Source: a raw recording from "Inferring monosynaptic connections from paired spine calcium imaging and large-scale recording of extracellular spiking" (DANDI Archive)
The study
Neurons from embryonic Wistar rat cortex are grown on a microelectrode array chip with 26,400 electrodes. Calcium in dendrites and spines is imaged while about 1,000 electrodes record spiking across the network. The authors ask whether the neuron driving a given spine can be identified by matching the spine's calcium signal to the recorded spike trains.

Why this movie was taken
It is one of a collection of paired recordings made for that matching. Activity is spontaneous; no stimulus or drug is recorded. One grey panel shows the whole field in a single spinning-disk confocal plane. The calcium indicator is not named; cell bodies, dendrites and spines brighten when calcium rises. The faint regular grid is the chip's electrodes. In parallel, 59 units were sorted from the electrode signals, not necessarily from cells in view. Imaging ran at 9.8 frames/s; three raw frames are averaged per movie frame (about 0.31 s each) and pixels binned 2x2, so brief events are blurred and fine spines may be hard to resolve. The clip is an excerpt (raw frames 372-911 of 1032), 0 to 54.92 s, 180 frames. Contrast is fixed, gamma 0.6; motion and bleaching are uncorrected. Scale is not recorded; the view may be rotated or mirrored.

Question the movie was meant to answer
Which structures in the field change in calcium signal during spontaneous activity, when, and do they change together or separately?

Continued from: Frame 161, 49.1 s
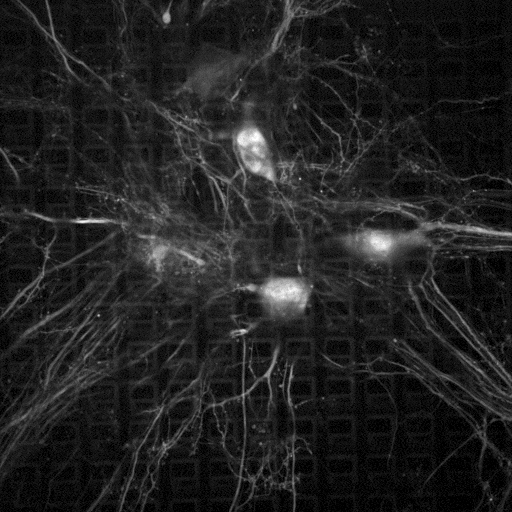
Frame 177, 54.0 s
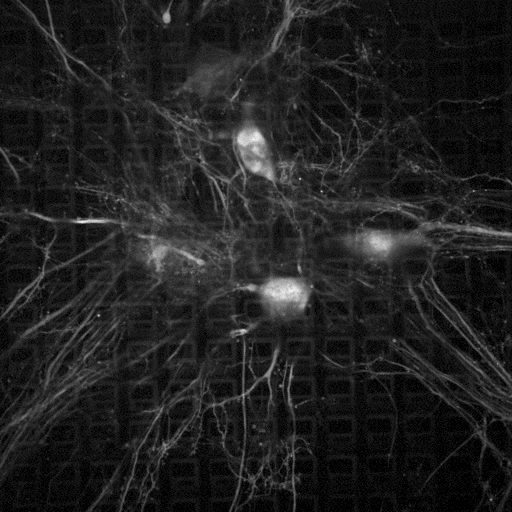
The network follows its ninth burst with four weak, partial events at 49.4, 50.0, 51.5 and 52.5 s, each matched by a firing peak on the electrodes about 0.2 s earlier. The right-hand neuron carries them in this field: its soma, thick processes and descending branches rise each time by roughly a sixth to a third of a full-burst response and fall between, so these are separate loads rather than one slow tail. The hazy upper neuron joins faintly. The beads over the left-hand cell gain only about a tenth of their full rise, and the elongated and round somata do not respond. They are small recruitments in their own right, not full bursts caught after their peak.

The right-hand neuron therefore seems to have a low threshold for joining network activity, or strong input from the units that are firing, while the round cell needs a larger burst. Frequent weak events may also keep synapses partly depressed. By 54.0 s the right-hand soma and branches have fallen below their 49.1 s level, so repeated small loads do not stall clearance. The elongated neuron dims slowly without another large discharge, so these events do not depend on one.

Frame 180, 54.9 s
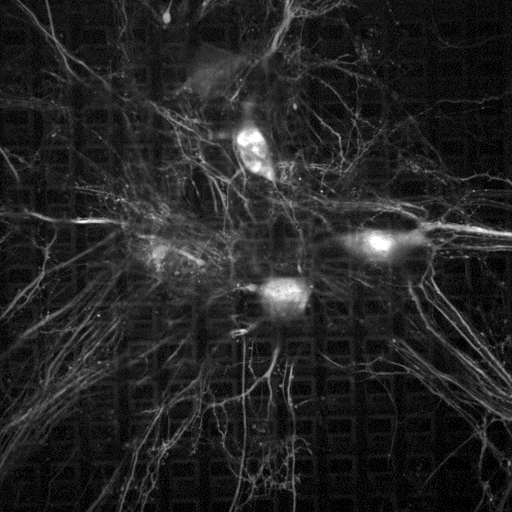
The network fires another full shared burst as the clip ends, about 6.4 s after the ninth and 1.8 s after the weak event at 52.5 s. Calcium is low at 54.0 s and peaks across the field at 54.3 s, so averaging again hides any leader; the electrodes record their largest firing peak of the clip at 54.2 s. The beads over the left-hand cell and the thin descending branches lose about four-fifths of their rise within 0.6 s, exposing the left-hand cell's smooth process, while the right-hand soma stays loaded and its thick processes hold about two-fifths.

Nearly every cell takes part. The elongated soma nears saturation and its branches flare, then fade quickly, probably reflecting several spikes plus synaptic input. The round soma brightens strongly, more than in any burst since the first, and the forked neurite below it follows, again as one cell. The hazy upper neuron gives one of its largest responses.

Overall, calcium changes mostly in shared events, but each event recruits its own subset: the right-hand cell joins nearly all of them, the round cell only some full bursts, and the elongated cell discharged hugely in two partial ones. The clearest event of a single small structure was the punctum's second rise at 17.8 s; no isolated spine event was resolved.

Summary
This cultured cortical network ignites itself: recurrent excitation probably recruits many neurons within a few hundred milliseconds, and the spikes and synaptic input load somata and dendrites with calcium that is then cleared. After a quiet start, broad bursts peak near 5.2, 9.8, 11.7, 17.2, 24.9, 32.5, 39.0, 44.2, 47.9 and 54.3 s. Partial events peak near 6.4, 27.9, 36.5, 40.8, 42.0, 43.0, 49.4, 50.0, 51.5 and 52.5 s, with very weak ones near 30.4 and 33.4 s. Electrode firing peaks accompany all of them. Intervals between broad bursts run from about 2 to 8 s, so recovery from synaptic depression alone cannot set the timing.

Each event recruits its own subset. The right-hand neuron joins nearly all; the round neuron and the forked neurite below it rise strongly at 5.2, 9.8, 47.9 and 54.3 s but are silent in others. The hazy upper cell is an active neuron. The elongated neuron takes part in most broad bursts and takes up very large loads at 36.5 and 40.8 s. Clearance follows size: beads and thin branches lose about four-fifths of their rise within 0.6 s, thick processes more slowly, and the right-hand soma over a time constant of about 1 to 1.4 s.

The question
The movie answers this largely. Somata, dendrites, fascicles and beads change together in the broad bursts, as at 5.2, 9.8 and 54.3 s, but with different strengths and membership. The round soma is absent at 11.7, 24.9, 39.0 and 44.2 s, and the elongated and hazy cells are absent at 44.2 s. In partial events few structures change: the right-hand and hazy neurons at 43.0 s, and the hazy neuron almost alone at 30.4 s. The elongated neuron's large discharges fall inside partial bursts; at 36.2 s the right-hand cell is already rising, one frame before it. A small punctum near the elongated soma re-brightens alone at 17.8 s. Quiet frames (0.0, 24.2, 32.2 s) give the baseline. In most bursts the leader is hidden within one averaged frame, and no isolated spine event was resolved.

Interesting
1. The elongated neuron responds hugely to two partial bursts and not at all at 44.2 s. It may receive input from a particular subnetwork, be released from inhibition, or fire intrinsic bursts once triggered. Confidence is high for the events, low for the cause. Matching its calcium to the sorted units, patch recording and blocking synaptic transmission would separate these.

2. Bursts of similar electrode firing recruit different cells: at 27.9 s firing nearly matches full bursts, yet the beads and round soma barely respond. Probably different parts of the network ignite. Confidence is high for the imaging, moderate for the cause. Comparing which units fire in each event would test this.

3. Beads over the left-hand cell flare in bursts where its smooth process changes little, though the process brightened strongly at 5.2 and 9.8 s. The beads could be boutons of other neurons' axons or spines receiving burst input. Confidence is moderate for the contrast, low for identity. Unaveraged imaging during glutamate receptor block with evoked axonal spikes should silence spines but spare boutons; synaptic staining would confirm.

